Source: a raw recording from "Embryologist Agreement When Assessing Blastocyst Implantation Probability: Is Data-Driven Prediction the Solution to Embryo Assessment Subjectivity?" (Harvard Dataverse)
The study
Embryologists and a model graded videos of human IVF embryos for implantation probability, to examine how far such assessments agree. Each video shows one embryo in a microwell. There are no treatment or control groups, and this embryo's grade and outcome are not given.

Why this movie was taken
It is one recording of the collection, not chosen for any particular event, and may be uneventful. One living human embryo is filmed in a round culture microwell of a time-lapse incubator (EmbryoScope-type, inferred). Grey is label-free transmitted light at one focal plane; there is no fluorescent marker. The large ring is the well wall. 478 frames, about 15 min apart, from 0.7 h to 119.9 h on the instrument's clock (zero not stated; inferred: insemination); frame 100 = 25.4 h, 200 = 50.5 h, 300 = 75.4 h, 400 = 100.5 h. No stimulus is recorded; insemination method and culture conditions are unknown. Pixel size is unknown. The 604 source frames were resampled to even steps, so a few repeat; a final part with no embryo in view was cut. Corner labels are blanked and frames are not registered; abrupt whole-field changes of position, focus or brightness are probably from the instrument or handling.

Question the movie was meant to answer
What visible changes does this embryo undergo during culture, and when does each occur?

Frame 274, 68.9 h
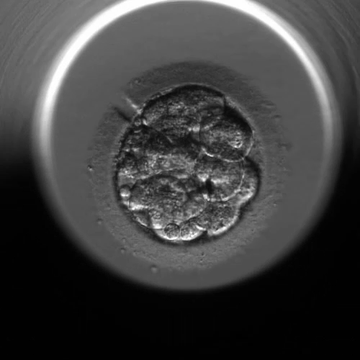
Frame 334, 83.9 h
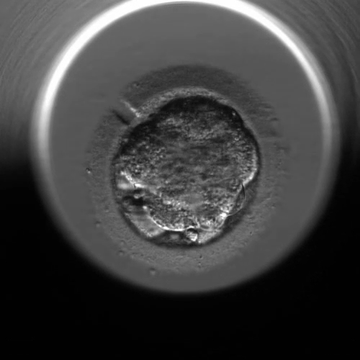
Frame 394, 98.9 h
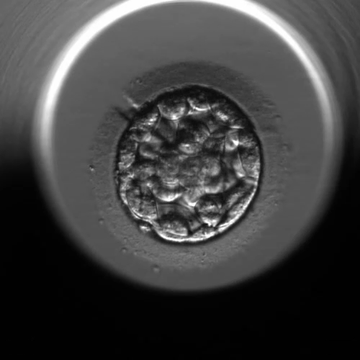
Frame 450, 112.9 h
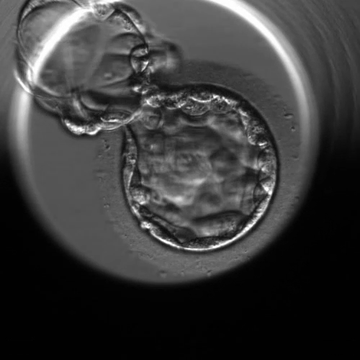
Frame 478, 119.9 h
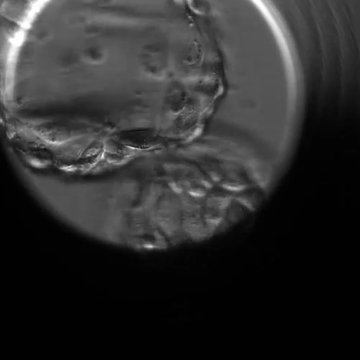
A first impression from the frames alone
Herniation starts within an hour of early cavitation, through a zona that still looks thick. Wide gaps between cells are first clear at 96.4 to 98.9 h. A bulge enters the channel at 99.4 to 99.7 h and is outside by 99.9 h, before a single large cavity is visible. Unassisted hatching usually follows full expansion and zona thinning (established knowledge). With a ready-made opening, the pressure needed for herniation may be reached almost as soon as the outer cells seal and pump (inference). Hatching would then be a poor clock for blastocyst maturity in opened embryos, which could mislead a grader or a model.

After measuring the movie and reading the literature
Pre-opened embryo hatches before its shell stretches much
A human embryo whose shell gained a narrow hole on day 3 began squeezing out of it about four hours after its first fluid spaces appeared, when the shell had stretched only about two percent, much as earlier assisted-hatching studies would predict.

What could not be tested comes first: no procedure record, no pressure or sealing measurement, no grades, and only 4 of 143 movies seen. The claim kept is narrow: in 2 of 2 embryos with a visible zona channel, exit through it began at about 1.3-2.7% zona stretch, and the 1 informative embryo without a visible channel stretched several times more without hatching.

A blastocyst in an intact zona normally pumps fluid, stretches and thins the zona, and later breaks out (established knowledge). This embryo's zona already had a hole. The channel is absent up to frame 273 and present at 274 (68.9 h), in the same step as a whole-field shift, so it was very probably made during handling (inferred).

The first reader's headline interval is wrong. Small fluid spaces are visible by 379-382 (95.2-95.9 h), and the embryo enters the channel at 396-397 (99.4-99.7 h): about four hours. The short interval is from zona stretch to exit. Tracked zona texture does not move outward until about frame 392, is displaced 0.45 +/- 0.16 px at 394 and 1.69 +/- 0.17 px at 397, on a radius of 94 px. No single large cavity is seen in the focal plane.

JBRR_568 also gains a channel near 69 h and exits at 2.1-2.7% stretch, but about five hours after first cavities, about two hours after stretch is detectable, and with one large cavity. That speaks against herniation 'almost as soon as the outer cells seal'. QJED_1109, with no visible channel, reaches roughly 19% and stays unhatched at 139 h; its fit uses half the circumference. ISUK_670 ends too early.

Processing could affect sizes, not the order of events. Compression and the 360-px frames limit sub-pixel values; no frames repeat at 378-410. My first lumen-area and zona-thickness measures are biased when the embryo touches the zona: they gave +6% area here and 20% thinning in JBRR, both more than the tracked stretch allows. The upper-sector thickness even rose, an edge-finder error.

The explanation is in print. PMC3606362 reports early hatching through laser openings in mouse and cites hatching through the hole as soon as expansion starts, with fewer cells. PMC13388058 reports that human day-3 laser hatching moves day-5 blastocysts from expanded to hatching or hatched stages. Hatching stage being a poor maturity clock in opened embryos follows from these. Only the two stretch values are new. A practical caution remains: 2 of the 4 movies seen contain an opening that the deposit record does not mention. Whether graders or the model were misled is untested; the source paper itself was not available.

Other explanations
1. Day-3 cell biopsy with cell removal also altering later timing: possible (about 25%), not separable without records; the exit route is the same. 2. Natural zona weakness: under 5%; a straight channel appears within one handling gap and in a second movie at nearly the same hour. 3. Focus, resampling or segmentation artefact: under 5% for the order and timing of exit, because it is progressive over consecutive non-repeated frames and the onset of stretch is found by two methods. 4. A larger cavity outside the focal plane: about 25%; it would undo 'before a single large cavity' but not the stretch result. 5. A fast, vigorous embryo: may explain 100 vs 107.5 h, but not exit at about 2% stretch (under 10% as sole cause). 6. The difference from QJED is embryo-to-embryo variation rather than the hole: cannot be excluded with one such embryo (about 15%).

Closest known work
Nearest: PMC3606362 (opened, passages): mouse laser opening; small openings 'associated with early hatching'; it reports Montag et al.'s reasoning that a drilled opening 'allowed hatching to occur through the opening as soon as the blastocyst started to expand', with fewer cells. Same mechanism and same maturity caveat; differs in species and in having no zona-stretch time course in the passages read. 
PMC13388058 (opened, passages): human day-3 laser hatching; day-5 untreated blastocysts mainly stage 4, treated mostly 5 or 6. Same shift in stage. 
PMC9271933 (opened, passages): human; zona thinning, unlike opening, is said to retain expansion and physiological zona thinning. 
PMC11854799 (opened, passages): review; trophectoderm herniates through day-3/4 openings as the blastocyst grows. 
PMC5911372 (opened, passages): mouse; some trophectoderm exits a 5 micron breach, but hatching finishes elsewhere. 
PMC13025827 (opened, passages): human day-4 drilling and herniation for biopsy. 
Left as new: only the stretch values at exit in two human embryos.

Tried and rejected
'Within an hour of cavitation' rejected. Lumen area by texture threshold (main +6%, JBRR +8 to +10%, QJED +21%) is biased outward on embryo contact; replaced by texture tracking. Edge-based zona thickness (JBRR about -20%, QJED about -36% at its thinnest usable reading) cannot be trusted as true thinning, because the embryo's dark border covers the inner zona on contact and JBRR's 20% is far more than its 2-3% stretch would give; several late values are outright failures. Searches for human time-lapse of herniation versus cavity size, and for grading bias from zona opening, gave no direct study.

